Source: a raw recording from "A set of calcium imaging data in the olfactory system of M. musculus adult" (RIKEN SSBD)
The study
In vivo two-photon GCaMP imaging of the adult mouse olfactory system, from sensory neurons to mitral/tufted cells, comparing activity during nasal airflow and during odors at several dilutions.

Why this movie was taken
It is one trial of a concentration series with acetophenone and guaiacol mixtures and blanks, collected to compare odors and dilutions; it was not picked for what it shows. The mouse is tracheotomized, with artificial sniffing (inferred, one cycle per 0.6 s). GCaMP3 in mitral/tufted cells (dendrites in glomeruli, inferred) brightens when calcium rises. Odor: mixture containing guaiacol, labelled 1:8100 (inferred from the file label; proportions unknown). No stimulus or breathing trace exists; onset at about 55 s is inferred from sampled trials of the series. Both panels show the same 509 x 24 µm strip, 0.66 µm per pixel, enlarged 3x. Top: lightly smoothed fluorescence. Bottom: dF/F against the 48-53 s mean, 4 µm blur: black no change, red +30%, yellow +80%, white +150% or more, blue -25%, cyan -50%. Detector offset is not subtracted. The 207 frames, 0.106 s apart, each average 3 scans and cover 48.0-69.8 s of a 73 s recording. Motion and bleaching are uncorrected. No glomerulus is labelled.

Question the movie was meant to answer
Does fluorescence along the strip change around and after the inferred odor time, and if so where, when and in which direction?

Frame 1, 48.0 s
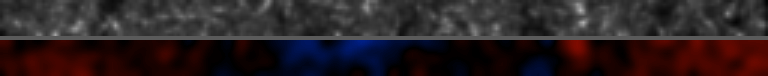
Mitral and tufted cells, the output neurons of the olfactory bulb, are at their pre-odor baseline here, about 7 s before the inferred onset. Each sends a primary dendrite into, typically, one glomerulus, where axons of sensory neurons sharing one odorant receptor release glutamate. Periglomerular and short-axon cells regulate that exchange, and granule cells inhibit the output neurons' lateral dendrites, so an odor can excite some glomerular outputs and suppress others. GCaMP3 reports the resulting calcium, smoothed over hundreds of milliseconds. Airflow alone can also drive the circuit, because many sensory neurons are mechanosensitive; here artificial sniffing probably supplies that rhythm. The trial asks whether a dilute guaiacol-containing mixture adds to this background or subtracts from it.

The tissue is dim and grainy, without clear glomerular borders, as expected for sparse resting GCaMP3 signal. Calcium signal sits modestly above the reference mean toward both ends and at one small spot, and below it along roughly 80 µm just short of the middle. Since this frame belongs to the reference period, these departures show baseline variability, not an odor response. Sniff-coupled or spontaneous activity could produce them, but so could slight brain movement or photon noise, and one frame cannot separate these.

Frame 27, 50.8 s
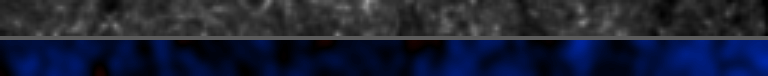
Before odor, the mitral/tufted dendrites and their surrounding neuropil do not sit at a steady calcium level; fluorescence rises and falls rhythmically, with peaks near 48.1, 48.7, 49.4, 49.9 and 50.5 s. The whole strip is below its mean at 48.4 s and above it at 49.4 s. At 49.8 s the far end is already high again while the stretch just short of the middle is still low, so that stretch runs late rather than dropping first. By 50.8 s nearly all of the strip is slightly low.

The 49.8 s pattern closely matches that at 48.0 s, 1.8 s or three inferred sniffs earlier, so airflow-driven sensory input probably paces the rhythm, with regions peaking at different sniff phases. Such broad, coordinated swings, about 6-10% either side of the mean in most regions, make photon noise an unlikely explanation. Small axial movements with sniffing, breathing or pulse remain possible. No net change has accumulated, so an odor effect must outlast or exceed this oscillation.

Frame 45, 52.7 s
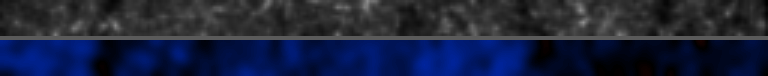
Before odor, calcium signal in the mitral/tufted dendrites swings up and down every 0.60 s, the inferred sniff cycle, strengthening the case for airflow pacing. Most of the strip is below its mean at 50.8 s, rises by 51.1 s, falls by 51.4 s, then repeats twice, ending low at 52.7 s.

The swing is not uniform. A roughly 75 µm stretch just past the middle, the near end, the far end and the stretch just short of the middle swing about 8-10% either side of their means, the wide region beyond the near end about 6%, and the region just before the far end only about 2%. Some of these limits coincide with dim gaps in resting fluorescence, so the units are probably glomeruli whose sensory inputs differ in airflow sensitivity, although none is labelled.

Bright spots stay in place, with sniff-timed movement within the plane below about 0.2 µm, so sideways motion does not explain the rhythm; axial movement could still contribute. The speed is no objection to calcium, because GCaMP3 protein loses half its signal in roughly 0.13 s at 37 °C [PMC4630588]. About six images per cycle are enough to compare the timing of regions. No sustained rise or fall has developed.

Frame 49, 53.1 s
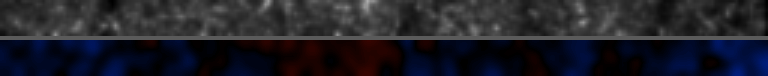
One inferred sniff cycle, seen in full, shows the calcium signal in mitral/tufted dendrites rising region by region rather than all at once. The far end brightens first, at 52.8 s; the near end and the stretch just past the middle follow at 52.9 s. The roughly 80 µm just short of the middle rises last, at 53.0 s, and is the only large region still slightly above its mean at 53.1 s, when both ends are low again.

Glomeruli whose sensory axons respond to airflow at different latencies, shaped further by local inhibition, could produce such staggered phases. Over the baseline cycles seen so far, the late stretch trails the far end by about 0.16 s and the near end by about 0.1 s, more than a quarter and about a sixth of a cycle.

The staggering argues against a single uniform focus shift, but tissue flexing with each sniff could imitate it. The fall takes about 0.2-0.3 s from peak to trough, which GCaMP3 can follow. No lasting change precedes the odor.

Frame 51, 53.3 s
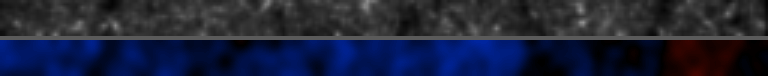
The mitral/tufted dendrites pass through the trough of one inferred sniff cycle and begin the next, again starting at the far end. The stretch just short of the middle, last to rise, is also last to fall: it loses its raised calcium signal by 53.2 s, when almost the whole strip is low, and drops clearly below its mean by 53.3 s. By then, roughly 50 µm near the far end has already swung from below to above its mean, while the region just past the middle is still sinking.

The far end's early rise, about half a second after its last one, repeats the sequence at roughly the sniff period, so the lag between regions is probably reproducible. The rising region starts abruptly at a dim gap in resting fluorescence, which suits a separate glomerulus receiving earlier airflow-driven input. Locally different tissue movement locked to sniffing could look the same. This is still baseline, before the inferred odor.

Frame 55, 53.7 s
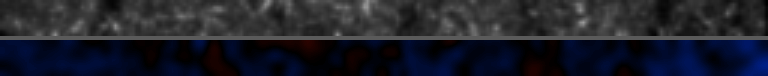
The mitral/tufted dendrites complete another inferred sniff cycle, and their regions rise in the same order as in the previous one. Calcium signal at the far end is strongest at 53.4 s, as the near end begins to rise. The near end and the stretch just past the middle are both high at 53.5 s, and the stretch just short of the middle joins only at 53.6 s, when the far end has already fallen. By 53.7 s most of the strip is low, with only weak patches left in and around the late stretch.

Each step comes about 0.6 s after its counterpart, so the lags persist for at least two cycles. Both ends lead the late stretch, which lies between two dim gaps; this fits separate glomeruli with their own airflow latencies better than one wave crossing the tissue. Sniff-locked flexing would also repeat faithfully, so repetition alone cannot exclude movement. The swing stays small and reverses fully, leaving no lasting change before the inferred odor.

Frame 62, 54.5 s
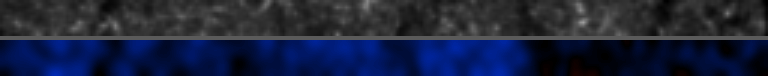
The mitral/tufted dendrites run through one more inferred sniff cycle before the odor, probably still driven by airflow. After a low point along the whole strip at 53.8 s, calcium signal rises first at the far end at 53.9 s, while the middle regions are still low. At 54.0 s the near end and the stretch just past the middle are up, but the stretch just short of the middle is still slightly below its mean. It joins at 54.1 s, is the clearest region still raised at 54.2 s, and all have fallen by 54.3 s. At 54.5 s the far end is already back near its mean, starting the next rise.

The late stretch therefore keeps its lag at both onset and fall, for a third cycle in a row, as stable airflow latencies in separate glomeruli would produce. The region past the middle ends abruptly at a dim gap, beyond which the signal barely swings, consistent with a separate, less airflow-sensitive glomerulus. Local sniff-locked movement in depth remains possible. No lasting change has appeared.

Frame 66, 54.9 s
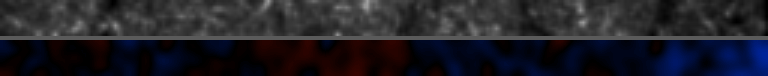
The mitral/tufted dendrites complete what is probably the last inferred sniff cycle before odor, with the regional sequence intact. Calcium signal rises at the far end by 54.6 s, while the near end is only beginning to climb. The near end and the stretch just past the middle are high at 54.7 s. The stretch just short of the middle follows at 54.8 s, when the far end has fallen back near its mean. By 54.9 s only that late stretch remains weakly raised, and the far end is clearly low.

The onset lag of about 0.1 s behind the near end has now held in each of the last four cycles. This supports region-specific airflow latencies, probably between glomeruli. Bright spots near the near end brighten and dim in place with the tissue around them, so slight sideways movement does not account for the swing; movement in depth is not excluded. No sustained change has begun.

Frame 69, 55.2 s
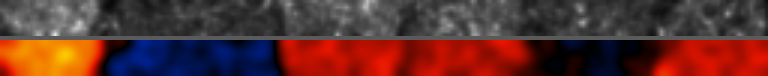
The mitral/tufted dendrites have probably begun responding to odor, since excitation at the near end now far exceeds the baseline sniff swing and starts close to the inferred onset. After a strip-wide low at 55.0 s, the near-end region (about 65 µm) climbs to about +17% at 55.1 s and +55% by 55.2 s. The two regions flanking the middle and the far end reach about +25%. The near end now rises alongside or ahead of the far end, and the formerly late stretch joins about 0.1 s earlier than its sniff rhythm predicts, suggesting stronger or faster receptor-driven glutamate release.

Only the near end is clearly beyond what a change of airflow could do: in a blank trial of this series the far half of the strip also rises by about 20% at about this time. The roughly 110 µm region beyond the near end stays near -8% while its rhythm predicts a return to the mean. A dip occurs there in the blank too, so suppression remains unproven. These borders follow dim gaps, and bright spots intensify in place, favoring separate glomeruli over movement. Whether the rise lasts is still open.

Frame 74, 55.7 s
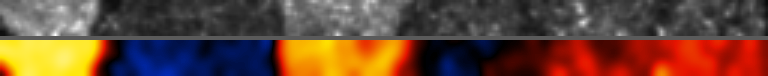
The mitral/tufted dendrites of different, probable glomeruli now diverge, as expected if odor drives some sensory inputs while other outputs are inhibited or lose input. Near-end calcium signal passes about +80% by 55.3 s and holds near +90%. The formerly late stretch just short of the middle climbs more gradually, to about +60% by 55.6 s. Neither falls at the expected sniff trough, although GCaMP3 decay would help merge successive inputs. The far end reaches about +35%.

The wide region between the two strongest responders has stayed about 6-10% below its mean for more than a full sniff cycle, missing its expected peak. In a blank trial the same region returns to its mean within 0.2 s, which strengthens the case for odor-linked suppression, either through inhibitory interneurons or through lost airflow drive. Just past the middle, the rise fades to around the mean by 55.7 s, so it was transient, and at about +20% it was no larger than the blank produces. The next region, flat until then, brightens within 0.1 s to about +20%, possibly through delayed recruitment. These opposite changes meet at stable borders, which whole-field movement would not readily produce.

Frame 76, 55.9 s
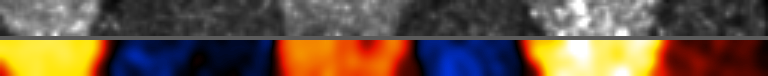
A third probable glomerulus has been strongly recruited: the roughly 85 µm region between the stretch just past the middle and the far end. Calcium signal in its mitral/tufted dendrites climbs from about +20% at 55.7 s to mostly above +100% by 55.9 s, overtaking the near end, which stays near +90%. This region barely followed airflow earlier, so sensitivity to airflow and to this odor evidently differ. Its surge comes about 0.6 s, one inferred sniff, after the near end's, so the second odor-laden sniff may have facilitated its input, with excitation among sister cells amplifying the rise. In a trial labelled 1:900 it also trails the near end by about 0.6 s, so the delay is not simply a sign of threshold drive at low dilution.

The stretch just short of the middle eases to about +45%, and the far end fades toward its mean. Just past the middle, signal sinks to about -11% when the sniff rhythm predicts a peak, so this is more than a simple trough. It was already fading before the new responder brightened, so that responder cannot have started the decline. In other work suppressed mitral/tufted calcium was nearly always matched by reduced glutamate input [PMC8059884], so lost sensory drive is at least as likely as inhibition. Bright spots intensify in place, so movement is an unlikely cause.

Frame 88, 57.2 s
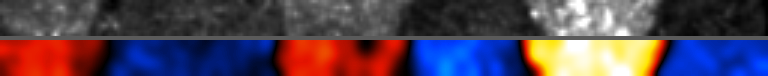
The mitral/tufted output now narrows toward one dominant responder. The third-recruited glomerulus, just before the far end, stays mostly above +100%, while the near end falls from about +90% to +25%. That slow fall could reflect sensory adaptation or growing inhibition.

The far end changes sign: calcium signal passes from about +10% through its mean near 56.3 s to about -20%. Just past the middle, signal sinks to about -25% without a sniff swing over two cycles, and the wide region beyond the near end stays about -10%. Interneuron suppression could do this, but so could loss of sensory glutamate release, including the tonic airflow drive; calcium in the output cells cannot separate them.

Sniff coupling persists in the two excited middle and far regions. The stretch just short of the middle peaks at 56.4 and 57.0 s, when the dominant responder dips, so their outputs keep nearly opposite sniff phases. The stretch now peaks about 0.15-0.2 s earlier in the cycle than before odor, having been the last region to rise; odor-driven input probably arrives sooner than airflow-driven input did.

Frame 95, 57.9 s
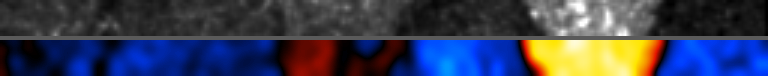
The near-end mitral/tufted output has shut off, leaving the odor response mainly in the dominant glomerulus and, more weakly, the stretch just short of the middle. Near-end calcium signal falls from about +25% to just below its mean by 57.8-57.9 s, without a sniff-timed rebound, and first on the side facing the wide region. Its bright spots dim in place, so sideways movement is unlikely. Sensory adaptation or growing interneuron inhibition could end the excitation; the slight undershoot is still no larger than a baseline trough.

The stretch short of the middle still follows sniffing: it peaks again near +30% at 57.5-57.7 s, one cycle after 57.0 s, as the dominant responder dips to about +75%, then sinks to about +7% as that one recovers to about +100%. Its half facing the region just past the middle returns nearly to its mean, suggesting weaker or uneven input there. Just past the middle and at the far end, suppression holds steady near -25 and -22%, by sustained inhibition or reduced airflow drive.

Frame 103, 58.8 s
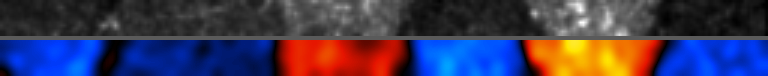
The near-end mitral/tufted output has passed from excitation into suppression. Its calcium signal sinks from just below the mean to about -23% by 58.8 s, without a sniff-timed rebound. This is deeper and longer than any baseline trough, and GCaMP3 decay alone would stop at baseline. Delayed interneuron inhibition and adapted sensory axons that also lose their airflow drive are both possible. Bleaching is unlikely, because the wide neighbor and the thin zone at their border barely change. The far end reversed similarly, but earlier.

The two remaining responders keep alternating. The dominant glomerulus dips to about +60% at 58.3 and 58.8 s, just when the stretch short of the middle peaks near +30%, and recovers to about +100% between. Different input latencies or mutual inhibition could explain this. The dips take about 0.3 s, which GCaMP3 can follow, and opposite swings in two regions do not suit a uniform focus shift. Both halves of the weaker responder rise and fall together, one simply weaker, so they are more likely one unit than two. Suppression elsewhere holds.

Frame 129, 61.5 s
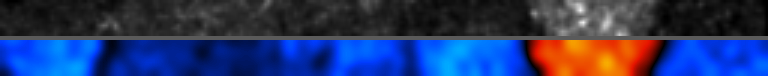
The weaker odor responder, the stretch just short of the middle, has stopped being excited, and the dominant glomerulus is fading too. Calcium signal in the weaker one's mitral/tufted dendrites still reaches about +27% at 60.6 s, matching its 58.8 s peak three inferred sniffs earlier, so the sniff-driven peak had not run down. It then drops below its mean by 61.1 s and to about -22% by 61.5 s, well under the slightly positive level at the matching sniff phase, 59.7 s. This abrupt loss, about 6 s after the response began, suggests that the odor ended rather than slow adaptation. Four odor trials of this series, this one included, lose the same region's signal between about 60.9 and 61.3 s, which fits a common stimulus end. Whether suppression follows is open, because the dip could still be a sniff trough.

The dominant glomerulus declines more slowly, from about +77% at 59.7 s to about +45% at 61.5 s at similar phase, perhaps because odor clears slowly from its receptors or excitation lingers. The near end sinks further, from about -23 to -31%, while suppression at the far end and just past the middle holds, so none of it depends on the dominant output staying at full strength.

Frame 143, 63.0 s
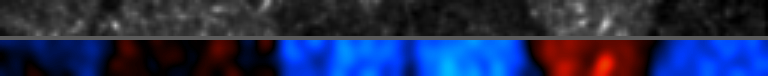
Release from suppression has probably begun, but only at one end of the strip. In the wide region beyond the near end, mitral/tufted calcium signal makes sniff-spaced peaks that climb from about -1% at 62.0 s to just above its mean at 62.5 and 63.0 s, with dips between. Airflow-driven input is probably regaining influence as inhibition or sensory adaptation fades. The near end lags: it stays near -31% until 62.3 s, lifts to about -23% at 62.5 s, then jumps to about -6% at 63.0 s. Two rising sniff peaks cannot yet show lasting recovery.

The weaker responder, just short of the middle, stays near -25% across more than two inferred sniffs, so its dip was genuine suppression after excitation and not a sniff trough. Just past the middle and at the far end, suppression holds near -33 and -25%. The dominant glomerulus fades unevenly, with sniff peaks falling from about +45% to +35% and troughs down to about +15%. Because neighbors recover separately across stable borders, local inhibition or input-specific adaptation explains this better than bleaching or a whole-field focus shift.

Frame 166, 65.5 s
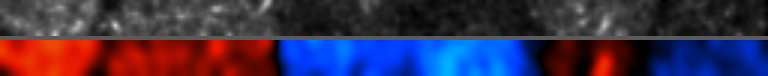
Airflow-driven output has probably returned to the near end and its wide neighbor, now overshooting at the near end. Near-end mitral/tufted calcium signal makes sniff-timed peaks of about +10% at 63.7 s, +20% at 64.3 s, +25% at 64.8 s and +32% at 65.5 s, while its troughs lift from about -17% to near its mean. The wide neighbor follows to about +18%. Fading inhibition, recovered sensory drive or rebound excitability could contribute; sniff-locked movement may enlarge the swing.

The far end has begun to escape too: from 64.1 s it swings with each sniff, its peaks lifting from about -19% to -13% and -9%, earlier in the cycle than the near end's as they were before odor. The two middle regions stay near -30 and -34% with almost no sniff swing, so their inhibition or input loss persists as the dominant output fades. That glomerulus now cycles between about +10 and +20%, peaking when the near end is low, with one bright, probably dendritic, spot near +40%.

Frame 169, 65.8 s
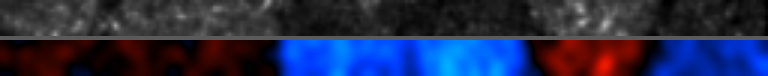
The recovered mitral/tufted output at the near end is still paced by sniffing rather than held raised. Its calcium signal falls steadily from about +32% at 65.5 s to about +4% by 65.8 s, and the wide neighbor falls with it from about +18%. At the matching inferred phase, 64.6 s, the near end was below its mean, so its trough is lifting too. Losing most of the rise in 0.3 s is within reach of GCaMP3 at body temperature, so movement is not needed to explain the speed.

The dominant glomerulus swings the other way, spreading from one bright spot to about +20% across its width at 65.7 s, then easing, so its low level at 65.5 s was partly a sniff trough. Opposite phases probably reflect different input latencies and argue against a uniform focus shift. Both middle regions remain suppressed. The far end dips back to about -18%, a sniff trough shallower than its earlier, unbroken -25%, so its recovery continues.

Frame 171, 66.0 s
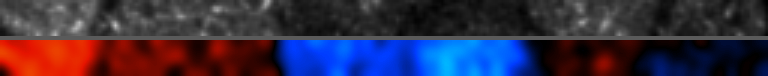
Airflow has probably driven another sniff's worth of output at the near end, and the rhythm there now rides on a baseline no longer suppressed. Its mitral/tufted calcium signal turns upward from just above its mean at 65.8 s to about +33% at 66.0 s, about one inferred sniff after the last peak. The fall stopped above the mean, higher than the previous troughs, so the low point has lifted too. The wide neighbor rises less, to about +12%, and the step at their border persists, as expected for separate inputs.

The far end eases from about -17% to -3%, higher than its peak one cycle earlier, so its sniff-driven peaks keep recovering. The dominant glomerulus again moves oppositely, sinking to about +5% apart from its bright spot. Just past the middle, output stays near -34% without a swing. The stretch just short of the middle lifts slightly, from about -28% to -24%, perhaps the first return of its sniff rhythm, but it is still clearly suppressed.

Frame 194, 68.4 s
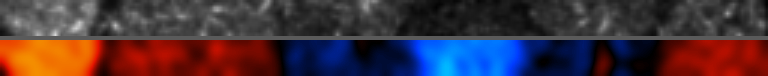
Suppression is probably lifting region by region, as airflow-driven input regains control of more mitral/tufted output. The stretch just short of the middle recovers its sniff swing: calcium signal rises from about -24% at 66.0 s to about -7% at 68.0 and 68.4 s, although it sinks to about -20% in the 67.6 s trough. Just past the middle, output stays near -34% with no measurable swing, so inhibition or lost sensory drive persists there, about 12 s after its early excitation faded.

At 68.4 s, four inferred cycles after 66.0 s, the near end has grown from about +33% to +51%, and the far end has passed from just below its mean to about +19%. Far-end troughs also lift, from about -17% to -7%. The wide region swings up to about +20%, so it too averages above its pre-odor level. Rebound excitability or stronger recovered drive could explain the overshoot.

The former dominant glomerulus now dips slightly below its mean, except at its bright spot, as its opposite-phase peaks fade. Such different trends across stable borders argue against uniform focus drift, though local sniff-locked movement may enlarge the swings.

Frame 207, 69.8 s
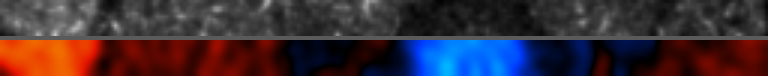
By the end of the movie, airflow probably paces most mitral/tufted output again, but from shifted baselines. The far end's calcium signal now falls only to about its mean at 68.7 and 69.4 s and peaks near +28% at 69.6 s, so its suppression has largely lifted. As it fades at 69.7-69.8 s, the stretch just short of the middle rises to around its mean, as it did one inferred cycle earlier. Its lag of about 0.15 s behind the far end matches the pre-odor lag, suggesting intact airflow latencies.

The near end swings between about +20% and +54%, so its overshoot now includes the troughs, and the wide region between about +3 and +20%; rebound excitability or stronger sensory drive could sustain both. Just past the middle, output stays near -34% without a swing, about 14 s after its excitation faded. The same region also ends suppressed in the three other odor trials examined but not in the blank, so persistent inhibition or lost airflow drive is likelier than a chance focus change. The former dominant responder stays slightly below its mean, except at its bright spot. The trial ends without full recovery, its regions having followed separate courses of excitation and suppression since about 55.1 s.

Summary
Mitral and tufted cells receive sensory-axon glutamate in glomeruli, while local interneurons restrain their output. GCaMP3 reports the resulting calcium. From 48 to 55 s, calcium in their dendrites swung every 0.60 s, by up to about 10% either side of the mean, with staggered regional timing, probably paced by airflow.

At 55.1-55.3 s, near the inferred odor onset, the near end and then the stretch just short of the middle became excited beyond this rhythm. A third probable glomerulus, before the far end, surged above +100% by 55.9 s. The wide region stayed slightly low; the region just past the middle rose briefly, then became suppressed. The far end and near end passed from excitation into suppression by about 57 and 58.8 s. During the response the stretch short of the middle peaked about 0.15 s earlier in the sniff cycle than before, nearly opposite to the dominant responder. At about 61.1 s it abruptly lost its excitation and became suppressed, probably because the odor ended, while the dominant one faded over several seconds.

From 62.0-62.5 s sniff-timed output returned region by region. By 69.8 s the near end overshot its baseline, while the region just past the middle remained suppressed. Inhibition, adaptation and changed airflow drive are all possible causes; calcium in the output cells alone cannot separate them.

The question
Yes: fluorescence changes strongly from about 55.1 s, in both directions and at stable places. At 48.0 and 53.7 s, departures from baseline are small and reverse. By 55.9 s, three regions are strongly excited, the two between them are below their means, and the far end is weakly raised. At 63.0 s only the former dominant responder remains clearly raised; both middle regions and the far end are suppressed. At 69.8 s the near end is raised again and the region just past the middle is still low. One blank trial of the series also rises by up to about 20% in several regions at 55.2-55.4 s, so the smallest early rises may reflect airflow or the valve. Averaged over a sniff cycle, however, the blank stays within about 12% of baseline, whereas here regions reach about +130% and -34%. That makes odor the likely cause of the large changes, although no stimulus trace confirms it. Movement in depth is uncorrected, and the unsubtracted detector offset makes percentages approximate.

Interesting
1. The strongest responder barely followed airflow before odor, and surged about 0.6 s, one sniff, after the near end. The same delay appears in the trial labelled 1:900, so it is probably a property of that glomerulus rather than of weak, near-threshold odor. Slow arrival of odor at its receptors, facilitation across sniffs or release from early inhibition could explain it; the mechanism is a guess. Presynaptic imaging with varied airflow would test it.

2. The near end went from excitation to suppression, then to an overshoot of about +20% to +54%. Rebound excitability or strengthened sensory drive could explain this. A near-end overshoot also follows odor in the other three odor trials examined, largest with the acetophenone mixtures, and is absent from the blank, so drift or movement is an unlikely cause. Sensory-axon imaging would separate the explanations.

3. The region just past the middle lost its sniff swing and stayed low for about 14 s, after the dominant output had faded. Its decline began before the dominant responder brightened, so that responder did not start it. The suppression recurs in all four odor trials compared and not in the blank. Other work found that suppressed mitral/tufted calcium was nearly always matched by reduced glutamate input [PMC8059884], so lost sensory drive is a strong alternative to persistent inhibition. Glutamate imaging in the same glomerulus, and longer recordings, would test this.

